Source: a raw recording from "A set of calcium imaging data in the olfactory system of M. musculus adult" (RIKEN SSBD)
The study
The authors use in vivo two-photon GCaMP imaging at several levels of the adult mouse olfactory system (sensory neurons, their axon terminals in glomeruli, mitral/tufted cells) to compare activity during nasal airflow and during odors at several dilutions.

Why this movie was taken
It is one of many trials, collected to compare airflow and odor conditions. It shows the olfactory bulb of a living, tracheotomized mouse, with GCaMP3 in mitral/tufted cells (probably dendrites in glomeruli; inferred). Artificial sniffing runs at one cycle per 0.6 s (inferred). Acetophenone 1:100 (inferred from the label) is given for 12 s; onset is not recorded but inferred at about 55 s, so the end would be near 67 s. Both panels show the same 330 x 24 µm strip. Top: fluorescence in gray. Bottom: dF/F against the 48-53 s mean; black no change, red, yellow, white increasing rises, blue and cyan falls. 296 frames, 0.095 s apart, each the mean of 3 scans, cover 48.0-75.9 s of an 81 s recording. Blurring is applied; there is no motion or bleaching correction.

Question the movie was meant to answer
Does mitral/tufted cell fluorescence change with sniff cycles or odor, and if so where, when and in which direction?

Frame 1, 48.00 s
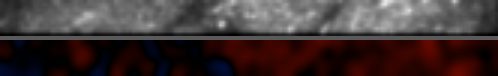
The mouse's olfactory bulb is at work here under artificial sniffing, before the inferred odor onset. Mitral and tufted cells, the bulb's output neurons, carry GCaMP3, which brightens as calcium enters during depolarization and spiking. The mottled signal forms roughly three patches separated by two oblique dim bands. The patches are probably glomerular neuropil packed with apical dendritic tufts, and the bands are probably gaps between glomeruli or blood vessels; the small bright dots may be dendrites cut in cross-section.

In mice generally, each glomerulus collects axons from sensory neurons expressing one receptor type, and these axons release glutamate onto the tufts. Periglomerular and granule cells return inhibition, so an odor can raise or lower output activity. Airflow alone can also drive some sensory neurons mechanically, so the tracheotomy, which lets nasal airflow be controlled apart from breathing, allows sniff-locked activity to be compared with the acetophenone response.

The cells are now near their resting calcium level. Fluorescence is slightly above the baseline mean across the middle and one end patch, while the other end patch mixes small rises and falls. This could be one phase of a sniff cycle, but noise or slight brain movement could look the same, and one frame cannot separate them.

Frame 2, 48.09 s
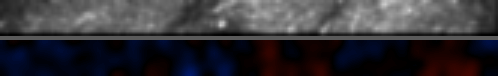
The mitral and tufted cells remain close to their resting calcium level, and nothing here amounts to a response to odor. The slight elevation has eased within 0.095 s: the middle and brightest end patches fall from about 6-7% above baseline to 1-2%, while the opposite patch moves from about 1% above to 2% below.

That drop looks fast, but it need not rule out calcium clearance. The baseline is an average over several sniffs, so the floor between inputs probably lies below it, and a fall toward zero is then only part of the way down. In cortical dendrites in slices, GCaMP3 fluorescence halves in about 0.19 s after a short spike train (PMC3465963), so losing a third or so of a small transient in one frame is plausible.

The larger fall is in the two patches that were raised, as expected if their tufts are clearing calcium left by an earlier input. Photon noise or slight brain movement could still produce a change this small, so one interval does not settle it. Testing for sniff locking needs repeats every 0.6 s, about six frames.

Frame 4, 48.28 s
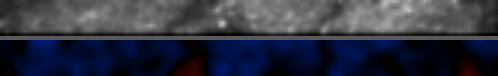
The mitral and tufted cells have dipped slightly below their average resting fluorescence in all three presumed glomerular patches, but the patches are no longer moving together. The brightest end patch reached its low, about 6% below baseline, one frame earlier and is already recovering to about 3% below, while the middle and opposite patches are still sinking to about 6-7% below. The dendritic texture stays in place.

Photon noise alone should not push most of the strip the same way, though it can explain the shifting islands, including the small rise in a dim gap. A steady decline since 48.00 s, roughly half a sniff cycle, suits GCaMP3 dimming as calcium clears between airflow-driven inputs, with one glomerulus turning round slightly ahead of its neighbours. A laser fluctuation would move all patches at once, so the staggered turn argues against it; a slight change of focal depth with the pulse or sniff remains possible.

Because the baseline averages several sniffs, a value below it need not mean inhibition; it may simply be the trough of a cycle. If sniffing drives it, fluorescence should recover near 48.6 s and the pattern should repeat.

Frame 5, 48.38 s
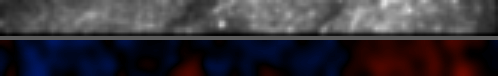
The tufts in the brightest end patch have probably taken up some calcium. GCaMP3 fluorescence there has gone from slightly below to weakly above baseline in 0.095 s, while the middle and opposite end patches stay mostly below it. The rise fills most of the patch and stops near the oblique dim band, as expected if the mitral and tufted dendrites of one glomerulus share excitation from their own sensory axons. Before odor, airflow could provide that drive, since sensory neurons with some receptor types respond more to airflow than others.

This selectivity makes a laser fluctuation, which I offered for the shared dip, a poor explanation for the rise. A local tilt or focus shift remains possible, because the bright dendritic spots in this patch also look stronger. The small rise in the other dim gap persists, but low resting fluorescence there exaggerates dF/F. One weak frame does not establish a sniff response; the rise should outlast this frame and return in the same patch near 48.98 s.

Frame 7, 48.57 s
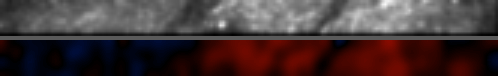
The mitral and tufted tufts in two of the three presumed glomeruli are probably gaining calcium, one slightly after the other. The rise in the brightest end patch outlasts its first frame, peaks about 11% above baseline at 48.47 s and is already easing. The middle patch goes from below baseline to weakly above it and then to its own peak of about 11% now, so the selectivity I noted for the end patch was partly a difference in timing. The opposite end patch stays slightly below baseline.

The oblique gap between the two active patches stays near zero, which places the signal in the dendritic neuropil and makes a laser fluctuation unlikely. A build-up over two to three frames suits GCaMP3 following airflow-driven excitation. The lag of about one frame could reflect glomeruli whose sensory neurons are recruited at different sniff phases, or different shares of tufted cells; in anesthetized mice tufted and mitral cells lock to different sniff phases even without odor (PMC7378796), and superficial tufted cells answer clean-air inhalation more often than mitral cells do (PMC6597857). A tilting focus shift is still possible; sniff locking requires the same order to return about 0.6 s later.

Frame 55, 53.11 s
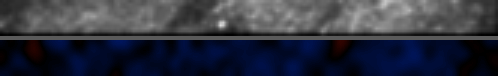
The mitral and tufted tufts remain in their pre-odor state, and their calcium rises and falls with every sniff. Since 48.57 s the brightest and middle patches have gone through regular pulses 0.6 s apart, typically 5-10% above baseline at the peak and about as far below at the trough. Nearly the whole strip is in a trough at 53.11 s, about 0.66 s after the previous one at 52.45 s, so this low level need not mean inhibition.

The brightest patch usually leads and the middle follows by about 0.07 s, as at 48.4-48.6 s, which favours airflow-driven input recruiting glomeruli at different phases. The opposite patch joins late and with less than half the amplitude in most cycles, but it is not silent: at 51.5-51.6 s it and the middle patch both reached about 11%, while the brightest patch reached only about 5%. Drive to single glomeruli therefore varies from sniff to sniff.

A fall within 0.2-0.3 s is compatible with the roughly 0.19 s half-decay of GCaMP3 reported in cortical dendrites (PMC3465963). The large dim gap between the opposite and middle patches changes little with the rhythm, and sideways movement at the sniff rate is very small, so lateral motion is a poor explanation. A small sniff-locked focus change cannot be excluded.

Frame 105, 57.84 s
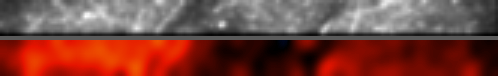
The mitral and tufted tufts have moved from rest into a strong, patterned calcium response, probably to acetophenone. All three presumed glomeruli leave their pre-odor range within about one sniff, between 55.6 and 55.9 s, and build over two to three more sniffs. Both end patches reach about 45% above baseline near 57.0 s, and the middle patch peaks lower and sooner, about 23% at 56.42 s. Simultaneous recruitment is expected if odorant arrives with one inhalation and reaches several receptor types.

The glomeruli differ most in what they do between sniffs. The end patch that barely joined the airflow rhythm now holds its calcium high and is still about 35% above rest at 57.84 s, while the brightest end patch has fallen from 37% to about 14% within one cycle and the middle patch from 15% to 5%. Sustained spiking, or GCaMP3 signals summing before calcium clears, could hold up the first; the others follow each inhalation more closely. Airflow sensitivity therefore did not predict odor response.

The middle patch looks nearly inactive at this instant only because it is near its trough; its receptor may bind acetophenone less well, or lateral inhibition may cap its output, and no clear suppression below baseline is visible. The brightest patch also bottoms out before the strongest, keeping its earlier phase. The rises weaken at the oblique bands and the bright spot in the middle patch stays in place, which favours separate receptor-specific inputs over brain movement.

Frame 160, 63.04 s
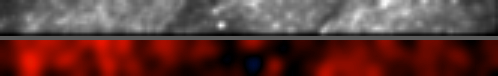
The mitral and tufted tufts have probably adapted while acetophenone is still present, since its inferred end is about 4 s away, and all three presumed glomeruli show it. The strongest patch peaks at about 18% above baseline at 63.04 s against about 45% near 57.5 s, and between sniffs it now drops to about 6%, so the level that had persisted between sniffs has mostly gone, leaving pulses. The brightest patch held sniff peaks above 30% until about 60 s, when it briefly exceeded the strongest patch, then fell to about 15%. The middle patch lost its odor-evoked increase first, returning by about 60 s to pulses of pre-odor size.

Sensory neurons commonly adapt as calcium feedback weakens their transduction current, and bulb inhibition can reduce glutamate release from their terminals. In anesthetized mice, the weaker glomerular responses after a 30 s odor were traced mainly to adaptation in the nose, because stimulating the olfactory nerve still worked normally (PMC4585128). The different rates here suggest that receptor type or local inhibition also matters. Some faded dendritic detail in the strongest patch allows a small contribution from focus.

The brightest patch still peaks about 0.1 s before the strongest, as it did before odor. The middle patch dips just below baseline at its troughs, as it also did before odor, so that alone does not show inhibition.

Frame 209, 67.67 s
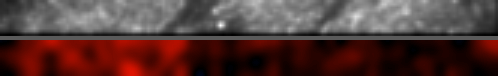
The brightest glomerulus has just lost its odor response, close to the inferred end of acetophenone, while the strongest responder keeps pulsing. Until then the odor drive had partly recovered: from about 64.6 s the brightest patch climbed back to sniff peaks of 28-32% at 64.7-66.5 s, and the strongest patch to 23-25%, without any return of the early odor response in the middle patch. Steady adaptation does not explain that recovery; shifting inhibition, brain state or odor delivery may contribute.

All three patches share a last pulse at 67.11 s, and GCaMP3 then dims over about 0.4 s, a plausible rate for calcium clearance. On the next sniff the strongest patch rebuilds from about 6% to 15%, still rising at 67.67 s, and the middle patch rises to about 5%, but the brightest patch stays near 4% where a pulse of 20-30% had been arriving each sniff. The brightest patch had usually been first to rise, so a mere delay is unlikely.

Removal of the odor would produce this abrupt loss if the brightest glomerulus needs a higher acetophenone concentration. Odorant lingering in mucus, or a more sensitive receptor, could keep the strongest responder active. The middle patch dips slightly below baseline at 67.49 s and returns, as in other cycles.

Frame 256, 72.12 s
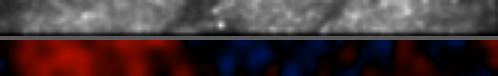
The mitral and tufted tufts that responded most to acetophenone still take up calcium with each sniff about 5 s after the inferred end of the odor, but their response is fading. Sniff peaks of about 24% above baseline at 67.8-68.5 s had fallen to about 18% by 69.7 s and 13% at 72.12 s, and the level between sniffs also sank. Before odor they joined the airflow rhythm only weakly, so residual acetophenone in the nose or mucus is a plausible driver, though slow offset of spiking could also fit.

The other two glomeruli did the opposite: odor-evoked calcium was gone within about one sniff. The brightest patch returned to small pulses around baseline, leading as before; it peaks around 71.93 s and is back near baseline by 72.12 s. The middle patch went further down. For about 3 s after 67.9 s its sniff peaks barely reached baseline and its troughs lay about 11% below, deeper than the roughly 7% before odor, with small peaks above baseline returning from about 70.8 s.

Reduced peaks as well as deeper troughs suggest a true drop in output, probably from lingering inhibition or adapted sensory neurons weakening the airflow drive. Uncorrected bleaching fits less well, because the peaks recover within seconds. Slow drift may add a small error, but it does not explain opposite changes in neighbouring glomeruli.

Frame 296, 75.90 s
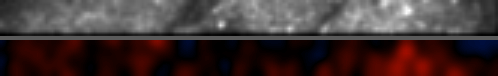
The mitral and tufted tufts have largely returned to an airflow-paced rhythm about 9 s after the inferred end of acetophenone, but not from the same resting level everywhere. The brightest glomerulus again leads with the largest pulse. Its GCaMP3 signal climbs from about 5% above baseline at 75.33 s to a peak of about 22% at 75.52 s, has mostly faded by 75.81 s, and turns up slightly at 75.90 s. Since about 72.5 s its pulses have been close to their pre-odor size from trough to peak, yet ride on a raised floor, so this is more a higher standing level than a stronger answer to each sniff.

The strongest odor responder makes only small pulses, also near pre-odor size, peaking at about 12% at 75.53 s, and it stays some 4-10% above baseline. That is little lower than its 72.12 s peak, so its fading has slowed. Residual odorant, a lasting rise in excitability, or incomplete calcium recovery could keep both end patches up.

The middle patch starts below baseline, crosses it later and is raised through 75.71 s, repeating the pre-odor order. With its peaks back to pre-odor size, bleaching is unlikely to explain its earlier low values; waning inhibition or returning airflow drive is more plausible. The standing rise in the brightest patch is greatest along bright dendritic detail, and the tissue has drifted by about 0.3 µm, so part of that floor may be positional.

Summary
Mitral and tufted cells receive glutamate from sensory axons in glomeruli, so calcium entering their tufts reports each glomerulus's input after local inhibition. Three patches, probably separate glomeruli, behaved differently here. Before odor, the brightest end patch and then, about 0.07 s later, the middle patch pulsed with nearly every sniff, about 5-10% either side of baseline; the opposite end patch usually joined weakly and late.

From about 55.6 s all three rose within one sniff, probably to acetophenone. Both end patches reached about 45% above baseline near 57 s, and the middle peaked at about 23%. The opposite end patch stayed high between sniffs, whereas the others fell back with each cycle. All then weakened, the middle returning to pre-odor pulses by about 60 s. Both end patches partly recovered at 64.6-67 s, so steady adaptation is not the whole account. After a last shared pulse at 67.11 s, the brightest patch lost its odor response within a sniff and the middle patch sank below its pre-odor level for about 3 s, while the strongest responder kept pulsing and faded over several seconds. By 75.5 s the brightest patch again led, on a raised floor.

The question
Yes, to both parts. Sniff-period modulation is clear before, during and after odor: the 0.6 s rhythm dominates fast fluctuations in the brightest and middle patches and is weaker in the third. Odor-period fluorescence rises in all three from about 55.6 s, largest and most sustained in one end patch, nearly as high at its peaks in the other, smaller and brief in the middle. Dips below baseline before and during odor are mainly sniff troughs and do not establish suppression; the lower peaks and troughs of the middle patch at about 68-71 s are better evidence of reduced output. Three further trials at this site show the same sniff order, a rise in all three patches, and a low middle patch afterwards. Attribution to acetophenone and exact latency remain uncertain because onset is inferred. Sideways sniff-locked movement is too small to explain the pulses, but focus changes are uncorrected.

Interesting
1. The patch most active with airflow was not the most sustained in odor. Its receptor neurons may be more mechanosensitive, while the other receptor binds acetophenone better. Confidence is high for the difference and low for the cause. Varying flow and odor dilution separately, while imaging sensory terminals, would test it.

2. Both end patches weakened, then partly recovered before the inferred odor end, while the middle did not. Receptor adaptation alone predicts a steadier decline, so shifting inhibition, brain state or odor delivery may contribute. Confidence is high in the recovery here and low in mechanism; it did not appear in every repeat trial. A photoionization detector with simultaneous terminal imaging would separate these.

3. At offset the glomeruli parted: one kept pulsing for seconds, one stopped within a sniff, and the middle one fell below its resting level. Odorant lingering in mucus at a sensitive receptor, and lateral inhibition or adapted airflow drive in the middle, could explain this. Confidence is moderate in the pattern and low in cause. Measured valve timing, different flush rates and local GABA-receptor blockade would test it.

